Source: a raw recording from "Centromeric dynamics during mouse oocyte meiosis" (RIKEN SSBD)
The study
Confocal time-lapses of mouse oocytes in meiosis, on SUMO, PIAS ligases, Sgo2 and PP2A at centromeres, and on centromeric cohesion.

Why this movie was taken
It is one of several recordings of oocytes expressing dominant-negative PIAS tethered to kinetochores through CENP-C. The linker is a Rec8 fragment, cleavable by its name here and non-cleavable (nc) in a companion set; comparing the two is presumably the purpose. This oocyte expresses mNeonGreen-PIAS(dn)-Rec8f-CENP-C. Left panel: fluorescence, maximum projection of 10 planes 2.6 µm apart; green is mNeonGreen on the fusion, magenta is H2B-mCherry (chromosomes). Right panel: transmitted light, middle plane only. 0.119 µm per pixel, field 30 µm. 145 frames, about 5.58 min apart, 0 to 803.1 min; no clock is printed. The stage at the first frame is not recorded. Limits: 4 frames are missing and black; whole-field jumps are probably the microscope re-centring; smoothed, gamma 0.8, one fixed contrast per channel, so a weak channel may show mostly background; bleaching is uncorrected; depth is lost in the projection. The recording was not chosen for what it shows and may be uneventful.
Question the movie was meant to answer (inferred): where is the fusion signal over time, and how do the chromosomes behave in an oocyte expressing it?

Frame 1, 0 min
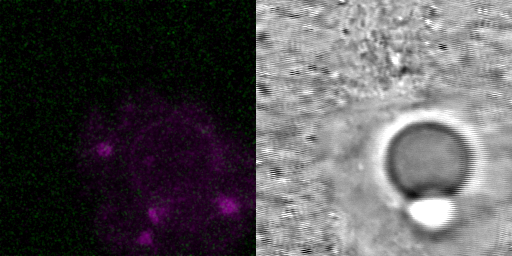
The oocyte is still in prophase I, with its germinal vesicle intact. The smooth nucleoplasm stands apart from granular cytoplasm and holds a large nucleolus about 10 µm across. H2B-mCherry gives a faint haze, a weak rim around the nucleolus and a few bright foci, probably chromocentres where pericentromeric heterochromatin clusters. No condensed bivalents are visible. The refractile body against the nucleolus is unidentified; it could be an injection oil droplet.

In mouse oocytes generally, cAMP holds CDK1 inactive at this stage. Once released, CDK1 breaks down the nuclear envelope, the bivalents condense and a spindle aligns them over several hours. At anaphase I, separase cleaves Rec8 cohesin along the arms, so homologues part, while Sgo2–PP2A keeps centromeric Rec8 dephosphorylated and uncut, holding sister chromatids together until meiosis II.

The fusion is meant to bring dominant-negative PIAS to kinetochores through CENP-C, opposing SUMO ligation there. Its Rec8 linker should let separase release the PIAS part at anaphase I, presumably to separate its action in meiosis I from that afterwards.

At present the mNeonGreen channel shows only scattered noise, with no convincing centromeric foci. Fusion protein may not have accumulated yet, or may be too weak to detect at this contrast.

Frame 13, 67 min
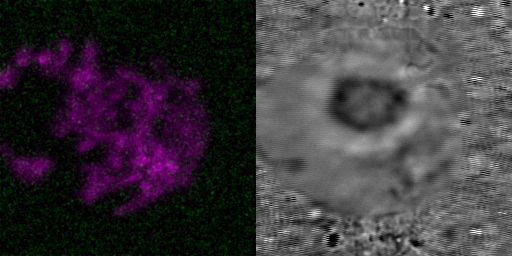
The oocyte is leaving prophase arrest, with chromatin condensing and germinal vesicle breakdown apparently beginning by 67 min. Until about 45 min the nucleus stayed smooth-edged; its round nucleolus was still nearly unchanged at 61 min. By 50–56 min H2B-mCherry had drawn together into coarse threads before its total signal rose, and now it fills irregular clumps separated by empty nucleoplasm; individual bivalents cannot yet be resolved. The nucleolus has become smaller, ragged and blurred, more than defocus alone would explain, and the nuclear edge is wrinkled and indistinct, although granular cytoplasm has not filled the nuclear space.

This order fits rising CDK1 activity, which in mouse oocytes generally drives condensin-dependent compaction, nucleolar disassembly and lamina breakdown. Continued H2B-mCherry synthesis could explain the roughly 20% rise in total signal between 56 and 67 min.

The refractile body is more likely a second, smaller nucleolus-like body than the oil droplet suggested earlier: it appeared as a sphere of about 5 µm within the nucleus at 56 min and is no longer visible. The PIAS fusion still shows no detectable centromeric foci.

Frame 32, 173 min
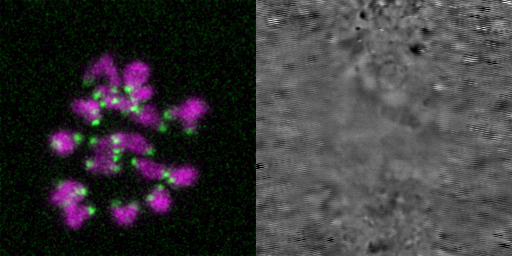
The oocyte has completed germinal vesicle breakdown and entered prometaphase I. The large nucleolus was gone by 73 min, leaving a remnant of about 2 µm until about 95 min. A wrinkled boundary, probably envelope remnants around a granule-poor zone, persisted until about 139 min, then lost definition.

H2B-mCherry shows condensation running from clumps at 84 min to discrete, compact bivalents by about 139 min. They remain scattered over roughly 20 µm, with no metaphase plate. Some elongated bivalents now carry foci at opposite ends, as expected if homologous centromeres are being pulled apart, but the spindle is unlabelled and stable biorientation cannot be established.

The PIAS fusion first appeared as sharp foci at 78 min, one frame after the nucleolus vanished, and has stayed at chromosome ends, where mouse telocentric chromosomes have their centromeres. In five companion oocytes, whose nuclei broke down 10–45 min into recording, foci likewise appeared within about 15 min of breakdown. Cytoplasmic fusion therefore probably gains access to centromeres then, rather than waiting for enough translation. The foci are brightest around 110–135 min. Their persistence fits a linker still uncut before anaphase.

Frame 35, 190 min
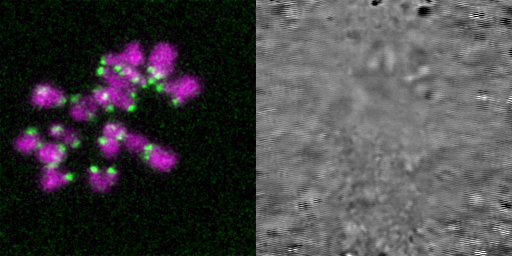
The oocyte remains in early prometaphase I: its bivalents are still being reshuffled, without yet aligning on a plate. Between 173 and 190 min neighbouring bivalents change position and orientation from frame to frame, and the two elongated ones lying side by side near the centre at 173 min lose that arrangement by 178 min. The set stays spread over about 20 µm. This fits kinetochores making and losing attachments, although rotation and projection also alter apparent orientation.

Several outer bivalents hold their centromeres inward and their arms outward; the lowest is V-shaped, with both homologues' centromeres facing the interior. In mouse oocytes generally, a growing microtubule mass pushes arms outward before bipolarity is established, so an unlabelled central spindle is probably doing this here. Such bivalents do not look stretched between opposite poles.

The PIAS fusion persists at centromeres with no obvious loss, and homologues remain joined, as expected before separase acts.

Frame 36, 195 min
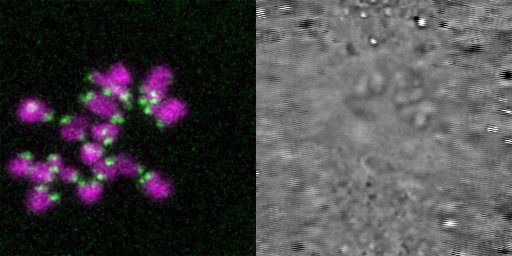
The oocyte is still in early prometaphase I, with local reshuffling of bivalents but no plate. The whole set has shifted in the field, so only movements relative to neighbours are informative. In the upper group, a small bivalent has separated from the overlapping cluster, and the V-shaped one at the lower edge has come roughly 1 µm closer to the central bivalents, its paired inward centromeres now harder to distinguish. Probably these kinetochores are sliding along or changing microtubule attachments, though rotation in depth could contribute.

Two upper bivalents stay elongated and roughly parallel, each with PIAS fusion foci at opposite ends about 4–5 µm apart. They may be pulled between opposite sides of a forming spindle, but two frames cannot show stable biorientation. The outer pair beside them and the lower outer bivalent still point centromeres inward and arms outward, supporting the central-spindle idea. The fusion remains at centromeres, with no homologue separation.

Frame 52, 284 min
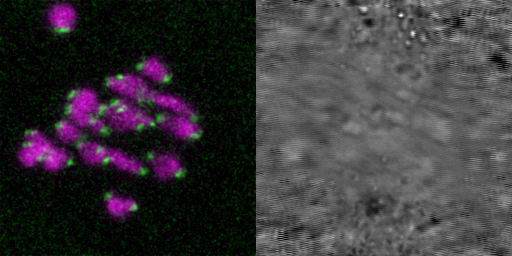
The spindle has probably become bipolar, and many bivalents are coming under tension along a shared axis. At 212–223 min most were still jumbled clusters. By 240 min several had begun to lie parallel, and by 257 min many were stretched side by side, some about 6 µm long, with PIAS fusion foci at opposite ends. This supports homologous kinetochores being pulled toward opposite poles, more strongly than the two-frame view at 195 min. The axis is inferred, since the spindle is unlabelled.

Congression is incomplete and partly reversed. At 257 min outliers lay beyond both sides of the group, with centromeres facing inward; by 284 min the one on the right is no longer separate and those on the left have clumped at the group's edge. Meanwhile one compact bivalent leaves: it touched the group at 245 min, and by 284 min a gap of about 7 µm separates them, its centromeres still facing the group. It has probably lost a stable attachment, or is mono-oriented.

Lack of a plate some 3.5 h after nuclear breakdown need not reflect PIAS interference, because many mouse bivalents need one or more rounds of error correction before stable biorientation [PMC3898714]. The fusion persists at centromeres and the stretched homologues remain joined, so there is no sign of anaphase.

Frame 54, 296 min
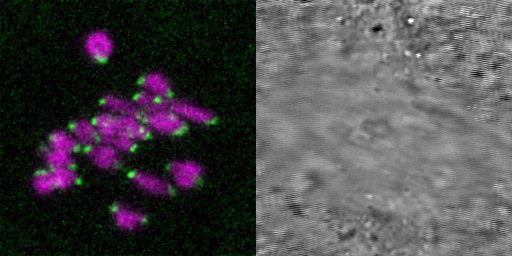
The oocyte is still congressing its bivalents in prometaphase I, and its most distant bivalent is now being brought in. This compact bivalent's gap to the nearest part of the group closes from about 7 µm to 4 µm, mostly before 290 min, and it moves with its centromeres leading. Because it approaches relative to its neighbours, re-centring cannot explain the change, although depth is unresolved. Probably its kinetochores have engaged microtubules, either pulled poleward or carried along spindle fibres by a motor such as CENP-E; attachment to both poles is not shown.

Elsewhere, many bivalents keep a common tilt with PIAS fusion foci at opposite ends, as if under tension, but they slide past one another rather than settling at one level. The left cluster remains at the edge with several centromeres facing inward, and the lowest bivalent is still V-shaped and offset. Organelle-poor cytoplasm around the chromosomes fits a spindle. The fusion stays at centromeres and no homologues have parted.

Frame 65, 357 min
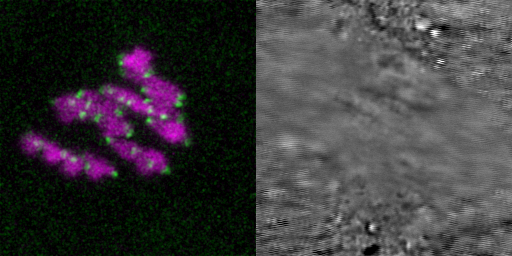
The oocyte is still in prometaphase I: it gathers its outlying bivalents but cannot yet hold the set on one plate. The distant bivalent joins the group between 301 and 307 min, after which no outlier remains on that side. Meanwhile the left cluster breaks apart, and one bivalent stays isolated across a gap of about 4 µm until 340 min before closing in by 346 min.

From about 301 to 340 min the main group forms a rough band across the inferred spindle axis, but by 357 min it has opened into rows running along that axis, including an end-to-end chain about 12 µm long. Bivalents are therefore probably still shifting between poleward excursions and return, as unbalanced or changing kinetochore attachments would produce. Spindle rotation could exaggerate the loosening in projection, and PIAS interference cannot be inferred without a control.

PIAS fusion foci persist at centromeres, though slowly fading, and I see no coordinated parting of homologues, so separase activation is not evident.

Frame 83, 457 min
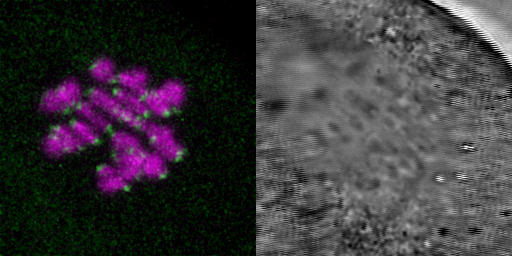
The oocyte remains in prometaphase I about 6.4 h after nuclear breakdown, still without a stable plate. The end-to-end chain breaks up by 374 min, and bivalents then form separated columns at 407 min and an open horseshoe at 424 min. By 457 min they are a rounder, closer group about 17 µm across. Many share a tilt with PIAS fusion foci at opposite ends, suggesting tension without alignment at one level. The tilt steepens around 407–424 min and then partly relaxes, so the spindle probably rocks. No homologues part.

The chromosomes also approach the cortex: the gap shrinks from about 11 µm at 390 min to about 7 µm by 441 min, then holds. This could be early spindle relocation, actin-driven in mouse oocytes generally, though here the inferred axis lies roughly parallel to the nearby surface.

The fusion stays at centromeres, but its foci have faded steadily to about half their brightness at 134 min, while H2B-mCherry has not. Companion oocytes carrying the non-cleavable linker fade alike before anaphase, so this is probably bleaching or turnover, not cleavage. Outside the oocyte the fusion channel is darker, so the "scattered noise" noted earlier probably includes cytoplasmic fusion or autofluorescence.

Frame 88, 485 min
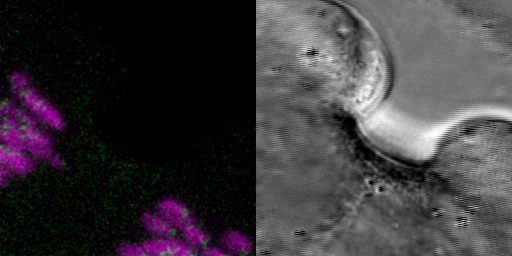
The oocyte enters anaphase I between 474 and 480 min, about 6.7 h after nuclear breakdown, and starts cytokinesis by 485 min. At 468–474 min bivalents lay parallel with PIAS fusion foci at opposite ends, in a loose band rather than a tight plate. Within one frame they had split into two sets about 16 µm apart, by 485 min more than 20 µm. Such synchrony implies separase cutting arm Rec8. Trailing chromosomes lie between the sets at 480 min; at least the upper one probably catches up. Transmitted light shows faint fibres along the separation axis, supporting the inferred spindle direction.

The surface then folds deeply inward between the sets, with a rounded lobe on either side. This is probably a one-sided furrow, as expected from a spindle parallel to the cortex; polar body formation is not yet established.

The fusion foci stay as numerous at 480 min but lose about 40% of their brightness from 468 min. Partial linker cleavage, freeing the mNeonGreen–PIAS part, is possible. However, companion oocytes with the non-cleavable linker lose 30–50% at anaphase onset, and H2B-mCherry dims here too, so depth, focus or general loss from kinetochores explains it as well.

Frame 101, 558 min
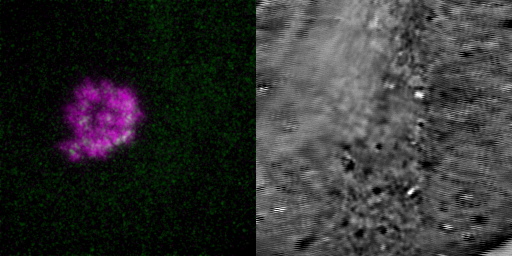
The oocyte is completing meiosis I: this chromosome set gathers into a compact mass, while the other set is out of view. At 496 min the arms still trail, with some weak PIAS fusion foci on the side facing away from them, as expected when kinetochores lead poleward. The set is packed by 508 min and oval by 524 min, and a stray at its lower edge later merges. By 547–558 min it forms a ring about 9–10 µm across with a paler centre. Mouse oocytes generally go from anaphase I to meiosis II without rebuilding a nucleus, and these chromosomes stay condensed. The ring is probably chromosomes arranged around microtubules seen near end-on, though a meiosis II spindle is not shown.

At 496 min the furrow is a narrow cleft, consistent with continued ingression. Polar body separation, and which daughter holds this set, remain unresolved.

Fusion foci are faintest at 502–513 min and then partly recover, reaching about half their pre-anaphase brightness by 558 min, when H2B-mCherry is back to its earlier level. Defocus alone therefore does not explain the loss. Linker cleavage could, but companion oocytes with the non-cleavable linker, and other cleavable ones, settle at about half to two-thirds of their pre-anaphase signal. The loss therefore does not report cleavage by itself.

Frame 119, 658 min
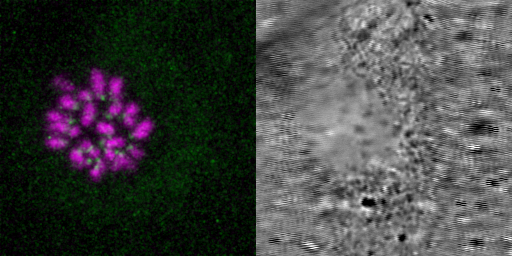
The oocyte has entered meiosis II without rebuilding a nucleus, and its chromosomes are individualising and probably being arranged by a new spindle. The ring becomes a kinked bar at 574 min and loosens into clumps spread over almost 20 µm by 591 min. From 608 to 658 min separate chromosomes gather into a rosette about 13 µm across. Many point arms outward and weak PIAS fusion foci inward, as expected around a central microtubule mass or a spindle seen near end-on. The organelle-poor zone around them supports this, but biorientation is not shown.

I count roughly 20 bodies, the number expected for a haploid set of dyads. Sister chromatids therefore appear to remain joined, consistent with protected centromeric Rec8, although overlap prevents an exact count. At 613 min the edge of another chromatin mass, probably the other set, appears briefly toward the nearby cell boundary. This set's broad expanse of cytoplasm favours the oocyte over a polar body.

From 591 to 658 min the fusion foci brighten by about two-thirds, far more than H2B-mCherry, and a diffuse signal grows in the cytoplasm around the spindle. Newly made fusion loading on centromeres would explain both, though autofluorescence could add to the diffuse part and better focus to the foci.

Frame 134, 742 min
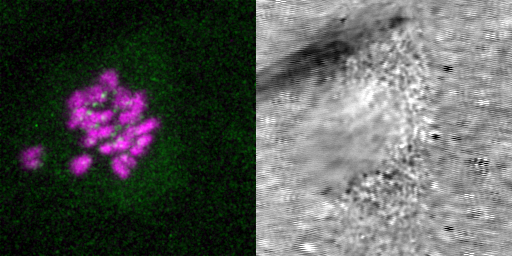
The oocyte remains in meiosis II. Its spindle has probably swung from an end-on view toward a side view, and a few chromosomes are not held with the rest. From 658 to about 703 min the rosette stays nearly constant, with arms outward and many weak PIAS fusion foci inward. By 742 min the set is narrower and overlapping, several chromosomes share a slant, and faint streaks in transmitted light replace the earlier speckled zone. This strengthens the end-on spindle reading at 658 min.

At about 714 min chromosomes begin to protrude from one edge. A two-lobed body is detached by 725 min and about 6 µm from its nearest neighbour by 742 min. It lies roughly along the streaks, so tilting may have exposed a chromosome already off the plate, or it may be moving poleward on unbalanced attachments. Its lobes could be a dyad's sister chromatids, still joined or prematurely separated; I cannot tell which.

The other chromosomes show no coordinated sister separation, so anaphase II is not evident. Fusion foci remain weak but present.

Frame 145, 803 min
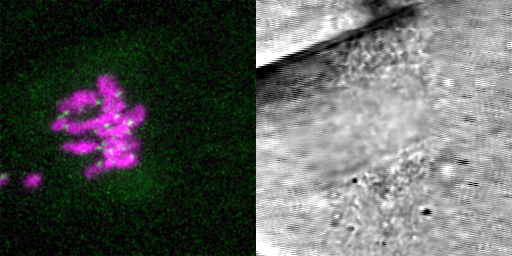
The oocyte is still organising its meiosis II spindle more than 5 h after anaphase I, and most of its chromosomes are now collecting on a plate. Between 753 and 770 min the rounded group resolves into parallel chromosomes, supporting a side view. By 803 min most form an uneven band about 11 µm long, crossing an organelle-poor zone whose long axis runs roughly parallel to the cortex, as in mouse metaphase II generally. Several chromosomes still protrude on one side, some with PIAS fusion foci facing the band and others near their outer ends, so attachment forces are probably unbalanced.

The detached two-lobed body comes apart: at 747 min it resolves into two pieces about 2.4 µm apart, each with roughly a quarter to a third of the H2B-mCherry of a nearby whole chromosome. By 753 min one piece remains outside and a small body has appeared at the group's edge, possibly the other returning. The remaining piece lies 4–8 µm from the plate until the end, when a second small body shows at the field's edge. This is probably a dyad whose sister chromatids parted prematurely, though two unrelated chromatids could have lain together.

The other chromosomes show no anaphase II, consistent with cytostatic arrest. Weak fusion foci persist and the diffuse signal around the spindle is now about twice its meiosis I level. Companion oocytes with either linker also show bodies off the meiosis II plate, so without an uninjected control this cannot be attributed to PIAS interference.

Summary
Meiosis I requires homologues to stay joined until separase cuts arm Rec8, while protected centromeric Rec8 keeps sister chromatids together. This oocyte starts in prophase I. Chromatin condenses from about 50 min, the nucleolus is gone by 73 min, and PIAS fusion foci first appear at 78 min. By about 139 min, compact bivalents carry the fusion at their centromeres. They reshuffle, many with arms outward (190 min), then stretch along a shared axis by 257 min, probably on a newly bipolar spindle. One bivalent leaves the group (245–284 min) before being gathered again by 307 min; alignment is repeatedly lost (357 min) and no tight plate forms. Homologues part synchronously at 474–480 min, fusion foci dim, and a furrow ingresses by 485 min. The set kept in view packs into a ring by 558 min and, without visible nuclear rebuilding, resolves into roughly 20 bodies by 658 min. A two-lobed body leaves the group by 725 min and splits at 747 min. By 803 min most chromosomes lie on an uneven meiosis II plate, with no anaphase II.

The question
Partly. The localisation is clear: the fusion is undetected at centromeres in the germinal vesicle (0 min) and sits there as sharp foci from 78 min until anaphase I. The foci halve in brightness between about 134 and 457 min, drop again at anaphase, and partly recover in meiosis II (658, 803 min). The drop cannot be read as linker cleavage: two companion oocytes with the non-cleavable linker fade before anaphase and settle at about half their pre-anaphase signal afterwards, no less of a loss than with the cleavable one. The chromosomes congress slowly and imperfectly, yet homologues separate together about 6.7 h after nuclear breakdown, against about 6–7 h in four companions with either linker. Sister chromatids mostly appear to stay paired into meiosis II. Whether dominant-negative PIAS causes the misalignment needs an uninjected control, which these recordings lack.

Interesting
1. Anaphase I starts from a loose band (468–480 min). The spindle checkpoint may tolerate imperfect alignment, since a few misaligned bivalents do not block mouse meiosis I [PMC3898714]. The loose band is fairly certain, attachment state is not. Test with Mad2 imaging, cold-stable microtubules and an inactive fusion.

2. A two-lobed body off the meiosis II plate splits into two small pieces (742–747 min), each with roughly a quarter to a third of the H2B-mCherry of a neighbouring chromosome. This is probably a dyad losing centromeric cohesion before anaphase II. The split is clear in projection, the pieces' identity is not. Test with centromere counts in chromosome spreads and Sgo2 and Rec8 staining, beside uninjected oocytes.

3. Foci brighten after anaphase I, and a diffuse mNeonGreen haze grows around the spindle from about 600 min. Continued synthesis and reloading of the fusion would explain both. I am moderately sure of that for the foci. A weaker haze also forms with the non-cleavable linker, so released PIAS fragment need not be its source, and autofluorescence may contribute. Test by tagging both ends of the fusion, blocking translation after anaphase, and imaging unlabelled oocytes.

